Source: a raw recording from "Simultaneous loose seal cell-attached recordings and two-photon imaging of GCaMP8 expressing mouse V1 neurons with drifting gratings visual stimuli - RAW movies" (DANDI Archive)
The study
Layer 2/3 neurons of mouse primary visual cortex were made to express calcium sensors by AAV injection (synapsin promoter). Lightly anaesthetized mice were imaged while a loose-seal, cell-attached pipette recorded one neuron's action potentials, to test how quickly and reliably fluorescence reports them.

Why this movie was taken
It is one of many such recordings, not chosen for what it shows. Mouse 478407 (male, Bl/6), about 143 µm deep; cell bodies and neuropil express jGCaMP8f, which brightens as calcium rises with firing. The recorded cell, a putative pyramidal neuron, is about 46% from the left and 19% from the top of each panel. Top: fluorescence, fixed contrast. Bottom: dF/F of the same field against each pixel's 25th percentile in the clip, black -14.2% to white +87.2%. Pixels 0.42 µm. Acquired at 122 Hz, 20 raw frames averaged per frame (about 0.16 s), so faster changes are blurred; 201 frames, 0-32.8 s, an excerpt. Smoothed; no motion or bleaching correction, so movement can also produce dF/F signals. Full-field drifting gratings (0.05 cycles/degree, 1 Hz): 90° 1.8-3.8 s, 225° 5.8-7.8, 45° 9.8-11.8, 315° 13.8-15.8, 90° 17.8-19.8, 45° 21.8-23.8, 45° 25.8-27.8, 225° 29.8-31.8.

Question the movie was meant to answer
Does fluorescence change in the recorded neuron, other cells or neuropil during the clip, and if so when and where, relative to gratings and recorded spikes?

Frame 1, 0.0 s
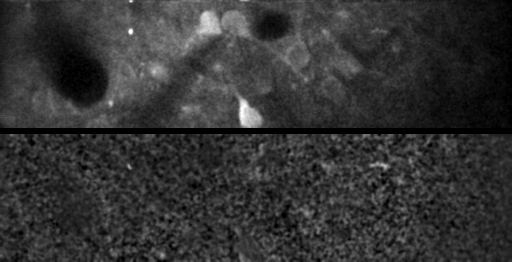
This is a patch of layer 2/3 visual cortex in a lightly anaesthetized mouse: neuronal somata embedded in neuropil, the mesh of dendrites and axons that gives the diffuse glow between them. Blood carries no sensor, so the large unlabelled ovals are probably vessels in cross-section. The oblique dark band, which narrows to a tip at the recorded neuron, is probably the recording pipette, whose glass also holds no sensor.

When a neuron spikes, voltage-gated channels admit calcium, which binds the calmodulin part of jGCaMP8f and brightens its GFP; buffering and extrusion then return calcium to rest. Pyramidal cells here are often orientation-tuned, so gratings of different directions should recruit different cells, while neuropil pools many inputs. The pipette supplies the spike times against which fluorescence can be judged.

The first grating is still 1.8 s away, and the network looks mostly quiet. The recorded neuron, a rounded soma between a brighter neighbour and a vessel, shows no clear dF/F rise. The brightest cell, a teardrop soma tapering into a process, is also near its baseline, so its brightness probably reflects heavy sensor expression or high resting calcium rather than a transient. One thin neurite segment far from the recorded cell stands above baseline, perhaps from spontaneous activity in a dendrite or axon, though slight movement could mimic this.

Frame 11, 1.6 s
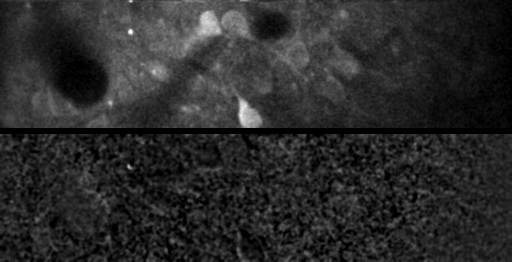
The network stays close to rest in the final second or so before the first grating, with no sustained calcium rise in the recorded neuron or its neighbours. Under light anaesthesia, layer 2/3 pyramidal cells often fire sparsely between stimuli, so a quiet baseline is expected. The pipette detects no spikes in the recorded cell here either, so its flat fluorescence reflects real silence rather than a spike lost in noise and averaging.

The thin neurite that stood above baseline at the start has faded by 0.3 s and does not brighten again. That speed fits a brief calcium transient, cleared by buffering and extrusion and followed by a fast sensor, though a small focal shift could also take a thin process out of the plane.

The teardrop neuron now has a bright rim along one side and a darker interior beside it, and the large vessel has a faint bright edge. These edge signals suggest slight tissue movement rather than calcium entry.

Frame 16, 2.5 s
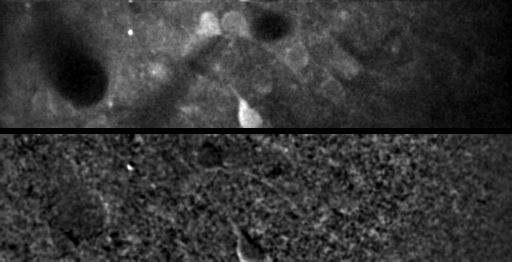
About 0.7 s into the first grating (90°), the neuropil may be responding weakly: its mean dF/F climbs by about 9 percentage points between 1.8 and 2.5 s, to similar extents across the whole field. Grating-driven input would raise calcium in many fine axons and dendrites at once, giving this kind of spread-out signal without any single cell standing out. The climb starts from a low point just before the grating, however, so part of it could be recovery or ongoing drive. The recorded neuron shows no somatic rise and the pipette detects no spikes from it.

The tissue is also shifting, by about a tenth of a micrometre over this second, which adds doubt to the neuropil rise. The teardrop neuron brightens along one flank and its process while darkening along the other, the recorded cell's bright neighbour dims, and the large vessel's edge sharpens. A thin oblique neurite also emerges below the small vessel by 2.5 s. It could be an active dendrite or axon, but its appearance alongside these paired edges makes movement into focus at least as likely.

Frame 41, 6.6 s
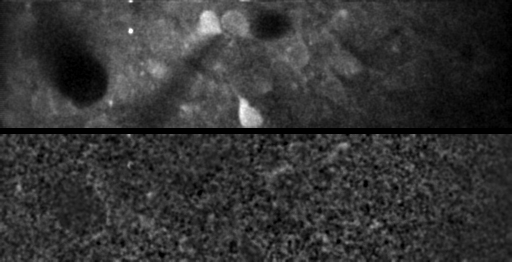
The patch has produced two brief, widespread neuropil waves with no grating on, probably spontaneous synaptic drive. Mean neuropil dF/F reaches about 10% at 4.3-4.6 s, falls to baseline by 4.9 s and returns to about 9% at 5.4-5.6 s. Both exceed anything during the first grating, so the rise I noted then cannot be called visual with confidence. Under light anaesthesia, stimulus-independent neuropil fluctuations are known to be coherent over at least 200 µm (PMC5519560). Several thin segments and spots beyond the small vessel stand out at 4.3-4.6 s, probably dendrites or axons caught up in the first wave.

During the second wave a whole soma beside the large vessel fills with calcium. It begins at 5.6 s, before the second grating (225°, from 5.8 s), peaks near 60% at 5.7 s and is a fading patch by 5.9-6.1 s, so spontaneous spiking is likelier than a visual response. A short neurite below the small vessel flashes at 5.6 s as well.

The tissue has meanwhile settled: the paired edges on the teardrop neuron and small vessel weaken by 5.2 s and are nearly gone by 5.9 s. At 6.6 s two faint segments appear beyond the small vessel with the edges quiet, so local calcium entry is plausible. The recorded neuron stays silent.

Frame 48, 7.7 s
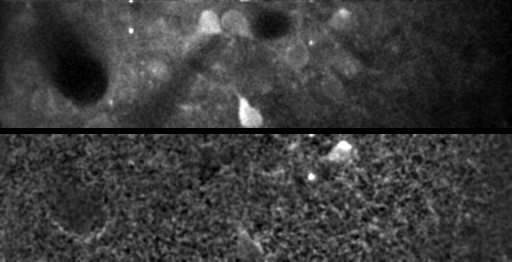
Calcium is again rising in whole cell bodies, now late in the second grating (225°). A soma beyond the small vessel brightens from 6.7 to 7.2 s, drops towards baseline at 7.4-7.5 s, then brightens more strongly at 7.7 s. One of the segments I noted at 6.6 s was probably the start of this response. A second soma, between the large vessel and the recorded cell's bright neighbour, peaks at 7.2-7.4 s and fades by 7.5 s. The neuropil climbs with them, to about 8% at 7.2-7.7 s.

Brief spike bursts, followed by rapid calcium clearance, probably explain the somatic rises. The first cell's two onsets are about 1 s apart, matching the 1 Hz drift, so its firing may follow the grating's phase as in simple cells, though two cycles cannot prove it. A small spot between it and the small vessel also flashes, perhaps an active bouton or dendrite.

The recorded soma shows no rise and no spikes are recorded from it. Rims on the large vessel still suggest movement, but that would not readily fill and empty a whole soma. The teardrop neuron's interior is also about 15% brighter from 7.0 s, so a slow calcium rise there is possible besides its moving rim.

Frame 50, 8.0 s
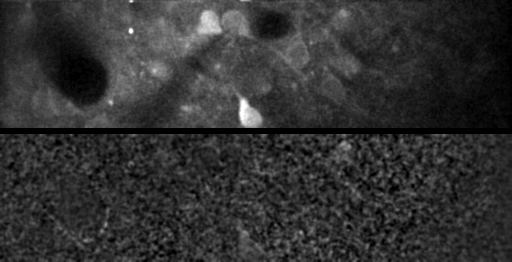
The active soma beyond the small vessel is clearing its calcium just as the second grating ends (7.8 s). It stays bright at 7.9 s, but only a faint residue remains by 8.0 s. Such a fast fall suggests that spiking has stopped or slowed sharply, letting buffering and extrusion take over while jGCaMP8f releases calcium quickly. Stimulus offset could explain the end of firing, but this cell also went dim between its two rises while the grating was still drifting, so a passing stimulus phase fits as well.

The small spot fades sooner, already weak at 7.9 s. A bouton or thin dendrite could clear calcium faster because it has more membrane for its volume, though its activity need not be tied to this soma.

Thin oblique neurites below the soma stand out briefly at 7.9 s, but the teardrop neuron's flank and the small vessel's edge brighten too, so movement is a strong alternative. The recorded soma still shows no clear rise.

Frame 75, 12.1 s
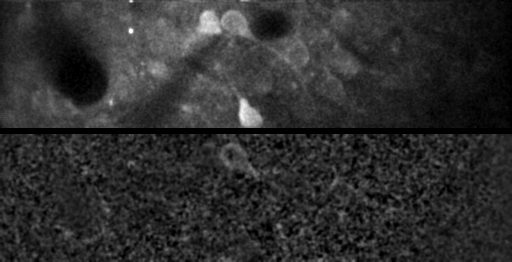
The recorded neuron now fires its first spikes of the clip, and its calcium begins to rise. The pipette detects a burst of seven at about 12.2 s, inside this averaged frame, so only part of the burst's calcium is captured yet. The cytoplasm brightens as a ring around a darker nucleus, where sensor is probably sparser or calcium arrives later, and a process leaving the soma brightens with it. The neighbouring cell and vessel edge stay quiet. The burst follows the end of the 45° grating by about 0.4 s, so an offset response or spontaneous firing are both possible.

During that grating, the soma beyond the small vessel was active at 10.2-10.3 s, back near baseline by 10.7 s, active again at 11.0-11.1 s and once more, briefly, at 11.5 s. It also responded at 225°, the same orientation drifting the opposite way, suggesting orientation tuning with weak direction selectivity. The rises are 0.8 and 0.5 s apart, so phase-locking to the 1 Hz drift is only partly supported.

A soma-sized patch by the large vessel's upper end peaks separately at 10.8 s. Between gratings, at 8.4-8.7 s, a tiny spot flashes just below the small vessel, perhaps a spontaneously active bouton or dendrite.

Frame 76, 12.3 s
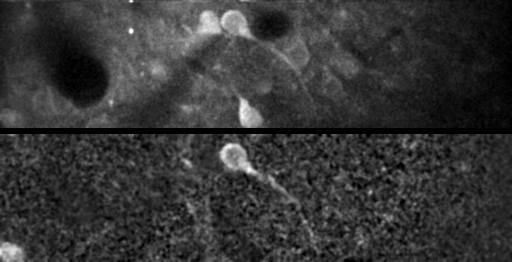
The recorded neuron's burst has now loaded both its soma and a long dendrite with calcium. Somatic dF/F jumps from about 10% to 40%, yet the pipette places the seven spikes at about 12.2 s and records none later, so this is the peak left by that one burst, whose start was diluted in the previous averaged frame, rather than new firing.

The process I saw at 12.1 s is now active for roughly four soma diameters, curving past the small vessel. Its thick, tapering base suggests a dendrite, probably invaded by back-propagating spikes that open calcium channels along its length. Its weaker far end could reflect attenuation, thinning or departure from the focal plane. The cytoplasm still outshines the nuclear region.

Another soma, at the field edge beyond the large vessel's lower end, brightens by more than half, and short neurites flash near the recorded cell. The neuropil rises with them by about six percentage points, alike across the field. The bright neighbour stays quiet, so movement is unlikely. With the grating off for 0.5 s, a brief shared drive, probably spontaneous, could have recruited both cells and the fine processes between them.

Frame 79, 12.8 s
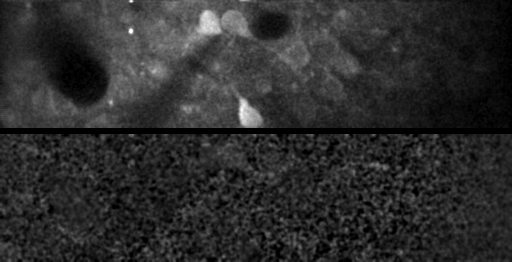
The recorded neuron has stopped firing and is rapidly clearing its calcium. Its soma falls from a peak near 40% to 22% at 12.5 s and below 10% by 12.6-12.8 s. With pumps and exchangers removing calcium and jGCaMP8f releasing it quickly, this is the fall expected after a single brief burst, and the pipette records no further spikes here.

The far dendrite disappears first, while its base remains faintly active at 12.5 s. Thin processes clear calcium faster, but this stretch was also dimmer and would sink into noise sooner.

The somatic ring gives way to a faint, more even fill at 12.5 s, because the cytoplasm dims faster than the centre. Calcium may reach and leave the nucleus more slowly, although in cultured hippocampal neurons the nuclear envelope adds no measurable delay (PMC1950097), so diffusion distance, slower nuclear clearance or out-of-focus signal could contribute.

The soma beyond the large vessel fades in parallel, and the neuropil falls back below its earlier level, compatible with a brief shared drive that has ended. No grating is on.

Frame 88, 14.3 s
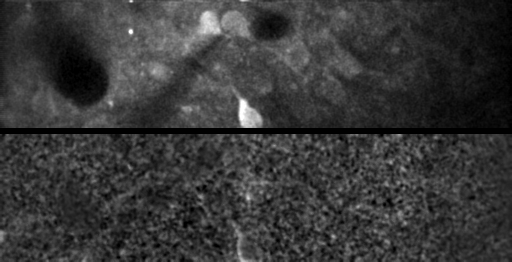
The recorded neuron fires a second, smaller burst after remaining near baseline from 13.1 to 13.4 s: the pipette detects four spikes at 13.7-13.8 s. At 13.8 s its soma and thick dendritic base are full of calcium, and the dendrite shows fainter, broken signal past the small vessel, probably reaching the short forked segment along its course. A similar path at 12.3 s supports repeated invasion by back-propagating spikes. The bright neighbour stays dark, so movement cannot explain it.

The rise coincides with the start of the 315° grating, but the first spikes come before or at its onset, and visual signals need tens of milliseconds to reach cortex, so the burst is probably spontaneous. Somatic dF/F, about 31% at its peak, still lingers near 13% at 14.3 s, without any further recorded spikes, so the drifting grating has not sustained firing.

Neuropil now brightens across the field, by about six percentage points at 14.3 s, with one small spot beneath the recorded cell, which could be early visual drive. The teardrop neuron's body and process also brighten by 10% or more at 14.3 s. The tissue has shifted by only about a tenth of a micrometre and the bright neighbour's interior barely changes, so calcium entry is likelier there than movement.

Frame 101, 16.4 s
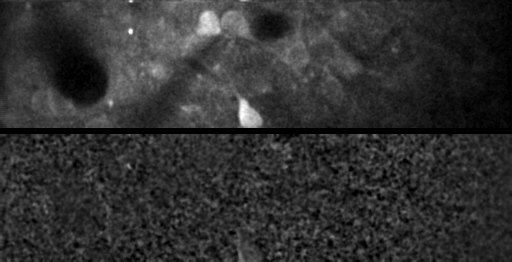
Under the 315° grating the neuropil builds up broadly while a tiny compartment flashes, with no soma filling sharply. Mean neuropil dF/F dips by 14.6 s, then climbs steadily to about 8% at 15.7 s and has fallen back by 16.4 s, after the grating ended at 15.8 s. That course fits visual drive to many fine processes, though spontaneous waves here have reached the same size.

Below the small vessel a spot, probably a bouton, a spine or a thin dendrite crossing the focal plane, flashes at 14.8-14.9 s, is dark at 15.4 s, then returns at 15.7-15.9 s with a weaker companion beside it. Brief calcium entry with fast clearance fits. The onsets are about 1.0 s apart, matching the 1 Hz drift, but two flashes cannot establish phase-locking. At 16.2 s, with the grating off, a neighbouring spot flashes in turn and is gone by 16.4 s.

The teardrop neuron stays 10-20% brighter through its whole body until about 16.4 s. Movement adds to its rim but would not hold its interior up, so a slow, modest calcium rise is probable. The recorded neuron shows no further rise and no spikes are recorded, so its burst at 13.8 s was not followed by firing during this grating.

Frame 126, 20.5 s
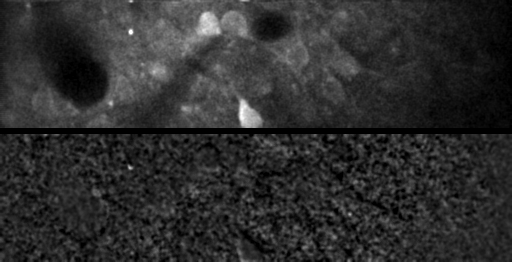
The second 90° grating (17.8-19.8 s) recruits no obvious soma in the moments sampled, and the recorded neuron stays near baseline. The soma beyond the small vessel, active at 225° and 45°, shows no clear rise. That fits its proposed tuning, though brief transients could fall between samples.

Small compartments account for the activity. A spot below the recorded cell's bright neighbour brightens at 17.1 s and more strongly at 17.7 s, then is gone by 18.4 s. It begins before the grating, so it is probably spontaneous calcium entry in a bouton, spine or thin dendrite. During the grating, a thin neurite skirting the large vessel's lower end stands out at 18.4 and 19.2 s and disappears by 19.8 s. Visual drive to an axon or dendrite is possible, but rims on the neighbour at 18.4 s and teardrop neuron at 19.2 s leave movement open.

By 20.5 s the tissue has clearly shifted: the teardrop neuron has paired bright and dark flanks and dark oblique lines appear, so the flash at the constantly bright punctum is probably movement.

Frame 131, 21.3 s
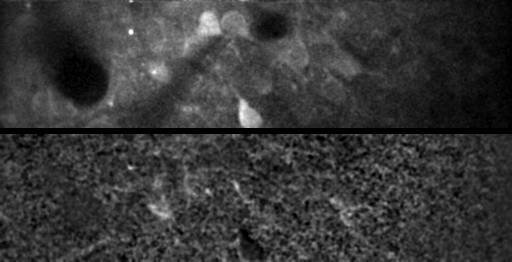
Without a grating on the screen, scattered neurites and neuropil begin to brighten together, probably a brief wave of spontaneous synaptic drive, as layer 2/3 can show under light anaesthesia. At 21.3 s, about 0.5 s before the next grating, a patch near the large vessel, a curved process beside the recorded cell's bright neighbour, a short neurite below the recorded soma and segments beyond the small vessel all stand out within one averaged frame. No soma there fills convincingly, and the recorded soma shows no rise.

A tiny spot below the bright neighbour acts earlier and separately: it flashes at 20.8 s, nearly vanishes at 21.0 s, peaks at 21.2 s and is fading at 21.3 s. It is probably the compartment active at 17.1-17.7 s, so repeated calcium entry in a bouton, spine or thin dendrite fits.

Tissue displacement persists, with the teardrop neuron darkened and the neighbour's lower rim bright, so a focal shift could contribute to the sudden neurite pattern.

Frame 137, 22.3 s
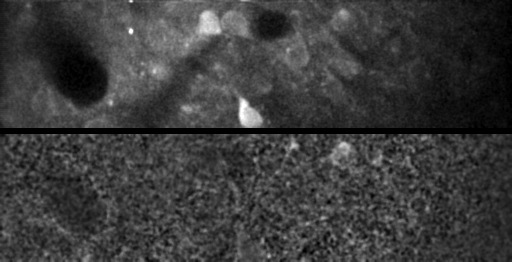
The 45° grating (on at 21.8 s) is now recruiting the soma beyond the small vessel, probably the cell active at 225° and during the first 45° grating. It is faint at 22.1 s and clearly filled at 22.3 s, around a darker centre, so spiking is probably loading its cytoplasm with calcium. A third response at this orientation strengthens the tuning idea. A spot between it and the small vessel, with a thin process, brightens too, as it did at 7.7 s; shared drive or a physical connection could explain this.

The neuropil also rises, from about 4% to 9% at 22.0-22.3 s: the sensor-free large vessel now stands out as darker than its surroundings, as expected if grating-driven input reaches many fine processes, although the wave at 21.3 s was nearly as large. The recorded neuron stays quiet.

The scattered neurites of 21.3 s had mostly gone by 21.5 s. The teardrop neuron then brightened through its body and process within about 0.3 s, around a darker nuclear region, just before the grating began, and has stayed 10-20% up since. The tissue moved little over that step and the bright neighbour's interior hardly changed, so calcium entry, probably from its own firing, is likelier than movement.

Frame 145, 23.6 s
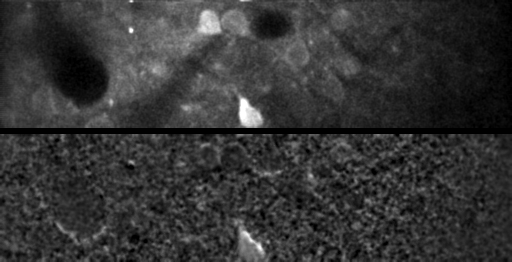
The soma beyond the small vessel has fired a second time under the 45° grating. It holds its calcium through 22.5 s, is near baseline by 22.8 s, refills clearly at 23.1 s and leaves only a faint residue by 23.5 s. Its two onsets are about 1.0 s apart, nearly one drift cycle, as they were at 225°. That supports phase-locked spiking, although its rises under the first 45° grating were more closely and unevenly spaced.

A different soma, at the edge of the field just beyond the large vessel's lower end, brightens at 22.8-23.0 s, while the first is dim, and fades by 23.1 s. It lies nearly 40 µm from the edge soma that was active at 12.3 s, so this is another cell. It may prefer another phase of the grating, though a single rise cannot show that.

A spot below and beyond the small vessel flashes at 23.4 s and is fading at 23.6 s, at the place of the spot that flashed with the first soma at 7.4-7.9 s, perhaps a bouton, spine or dendrite. The recorded neuron stays quiet. The teardrop neuron's interior reaches 20-30% above rest, so its slow calcium rise probably continues, while its bright flank and both vessels' lower rims point to renewed movement as well.

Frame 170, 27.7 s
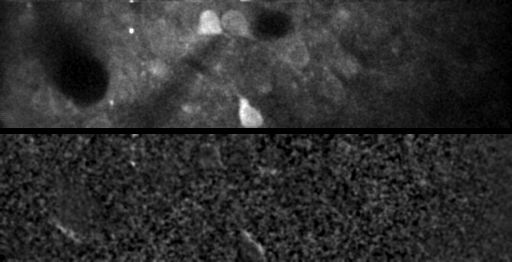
The soma beyond the small vessel has responded to the 45° grating again, its fourth response along this orientation when the opposite-direction 225° grating is included. It begins about 0.3 s after onset, at 26.1 s, stays full of calcium from 26.2 to 26.9 s with a peak near 90% at 26.7 s, then falls steeply and is quiet by 27.7 s, while the grating still drifts. Selective visual drive probably makes it spike. This time there is one sustained response rather than two separate rises, so phase-locking is less regular than earlier trials suggested. The signal is strongest on one side of the soma, perhaps because its nucleus sits off-centre.

The soma by the large vessel's upper end, active at 10.8 s under 45°, fires again at 26.7 s, 0.9 s into this grating, so it may share the preference. Between gratings, a soma near the constantly bright punctum fires alone at 24.4-24.7 s, probably spontaneously, and the edge soma active at 22.8 s forms a ring of calcium at 23.9 s, just after the previous grating ended. A tiny spot farther out than the first cell flashes at 24.3 s.

The recorded neuron stays quiet, and the neuropil shows only small rises, of about 5% at most. The teardrop neuron's body returns to baseline by about 25 s.

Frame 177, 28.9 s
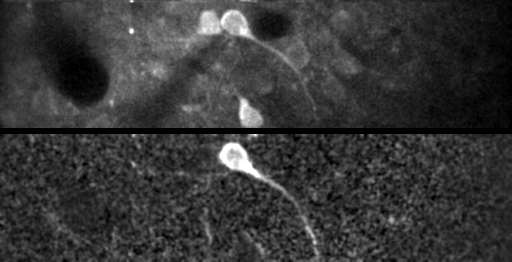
The recorded neuron starts its third and apparently strongest burst, this time with no grating on: the pipette detects its first spikes at about 28.6 s, within a run of firing. A faint cytoplasmic ring and dendritic base appear at 28.7 s, then the soma fills to about 70% by 28.9 s, the same two-step onset seen at 12.1-12.3 s. Averaging of the first spikes, followed by calcium accumulating as firing continues, explains it. The nucleus brightens less than the cytoplasm, consistent with calcium arriving there later.

The dendrite is now active without a break to the edge of the field, so back-propagating spikes probably invade its whole visible length. A thin process beside the soma and a short neurite below it also brighten; they may be its other branches.

This burst begins about 0.8 s after the 45° grating ended, against 0.4 s for the first, which weakens an offset response and favours spontaneous drive. The bright neighbour stays quiet. Earlier, at 28.0-28.2 s, a short neurite beyond the small vessel flashes separately.

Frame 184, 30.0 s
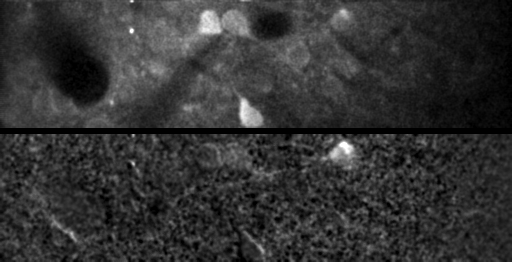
The recorded neuron completes a 16-spike run of firing, recorded from 28.6 to 29.3 s without a grating, and its calcium follows in two waves. By 29.0 s its soma has dropped to a moderate, even fill of about 40% and the distal dendrite has gone dark, then soma and dendrite reload to above 70% at 29.2 s and stay high at 29.3 s. Decay cannot produce that second rise, so later spikes in the run probably invaded the dendrite again. The nuclear region is now brighter relative to the cytoplasm, consistent with slow nuclear calcium left over from the first wave. With spiking over, the soma clears more slowly than after the shorter bursts, still near 30% at 29.7 s and 19% at 30.0 s.

The soma beyond the small vessel fires too, from 29.3 s, as the recorded neuron's spiking ends, and a short neurite beside it follows at 29.5 s. This precedes the 225° grating (29.8 s), so the cell is not driven by gratings alone, as I had implied; drive shared with the recorded neuron is possible. It is nearly quiet by 29.8 s and bright again at 30.0 s; early visual drive fits its tuning, but more spontaneous firing is possible. Rims on the teardrop neuron and large vessel still indicate movement.

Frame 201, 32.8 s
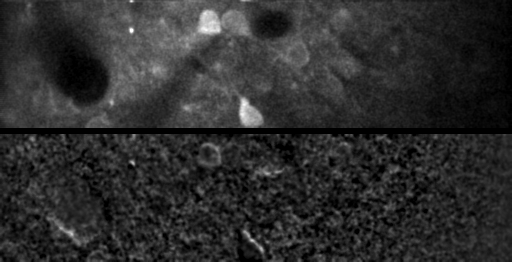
The soma beyond the small vessel gives its strongest response of the movie to the final 225° grating (29.8-31.8 s), probably through intense spiking. After the rise at 30.0-30.2 s it dips, fills again from 30.5 s with a short process, peaks above 150% at 30.8 s and falls to 30% by 31.3-31.5 s; a smaller rise at 31.6-31.8 s suggests further spikes just before offset, and it is nearly cleared by 32.3 s. This supports its orientation tuning. The three peaks are about 0.8 s apart, and the last two fall at nearly the same delays after onset as its peaks under the first 225° grating, so some phase modulation is plausible, though the spacing is not exactly one drift cycle.

The soma at the field edge just beyond the large vessel's lower end, probably the one active at 22.8 s, starts at 31.0 s as the first cell weakens, peaks at 31.3 and again at 31.6 s, and is quiet by 32.3 s. A spot near that vessel flashes at 31.3-31.6 s, perhaps a bouton or dendrite.

The recorded neuron's leftover calcium drains away and no spikes are recorded from it, and the neuropil shows only small rises. The bright neighbour shows a persistent rim without filling, so movement is likelier than firing.

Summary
Spikes open voltage-gated calcium channels, jGCaMP8f reports the calcium that enters, and buffering and extrusion then clear it. In this sparsely active patch, the recorded neuron stayed silent until a burst of seven spikes at about 12.2 s; four more came at 13.7-13.8 s and sixteen at 28.6-29.3 s. Its calcium peaked at 12.3 and 13.8 s, and twice, at 28.9 and 29.2 s, within the last run. Calcium filled soma and dendrite, probably through back-propagating spikes, and mostly cleared within a few tenths of a second after the short bursts, more slowly after the long one.

The soma beyond the small vessel instead followed the 225° and 45° gratings, rising at 6.7-7.9, 10.2-11.5, 22.1-23.3, 26.1-27.0 and 30.0-31.8 s, with one rise between gratings at 29.3-29.5 s. Other somata fired briefly: one beside the large vessel at 5.7 s, one at 7.2-7.4 s, one by that vessel's upper end at 10.8 and 26.7 s, one near the bright punctum at 24.6 s, and two different cells at the field edge, one at 12.3 s and the other at 22.8-23.0, 23.9 and 31.0-31.8 s. Small compartments, probably boutons, spines or thin dendrites, flashed separately. Neuropil rose in brief field-wide waves of up to about 10%, with and without gratings. Slow tissue movement probably caused most vessel rims; the teardrop neuron's whole-body rises at 14.3-16.4 and 21.6-24.6 s were probably slow calcium signals with movement added.

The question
The movie mostly answers this. The recorded neuron's fluorescence rises with each of its three recorded spike groups and at no other time, filling soma and dendrite at 12.3, 13.8, 28.9 and 29.2 s. None of the groups fits a visual response: two fall between gratings, and the 13.7-13.8 s burst begins before or at 315° onset. The soma beyond the small vessel responds during every 225° and 45° grating and shows no clear rise at 90° or 315° in any frame. Neuropil averages about 2% higher during gratings than in the second before, positive in six of eight, but no larger than its spontaneous waves (4.3-4.6, 5.4-5.6, 21.3 s), so a grating response is not established. In other work, neuropil under light anaesthesia shows reliable grating responses as well as coherent stimulus-independent fluctuations (PMC5519560). Averaging hides exact timing, and this cell fired no isolated single spikes, so sensitivity to one spike is untested here.

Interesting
1. The recorded neuron's spikes cluster into bursts within long silences. At 12.3 s an edge soma and the neuropil rise with it, and at 29.3 s the soma beyond the small vessel fires as its spiking ends. Brief network up-states or intrinsic bursting could cause this. The clustering is clear, but the sample is small and the cause a guess. Longer cell-attached records, then whole-cell recordings of membrane potential, would separate network drive from intrinsic bursting.

2. The soma beyond the small vessel responds to opposite drift directions, often with rises 0.8-1.0 s apart, but once (26.1-27.0 s) with a single sustained rise. This suggests orientation tuning and some simple-cell-like phase modulation. I am moderately confident of the tuning, less so of phase-locking. More directions, varied drift rates and unaveraged frames would test both.

3. In the recorded neuron, a cytoplasmic ring gives way to a more even fill (12.3-12.5 and 28.9-29.7 s), suggesting delayed nuclear calcium. This is tentative: in cultured hippocampal neurons the nuclear envelope adds no measurable delay (PMC1950097), and out-of-focus light or sensor in the nucleus could mimic it. Separate nuclear and cytoplasmic sensors, imaged at full speed, would test it.

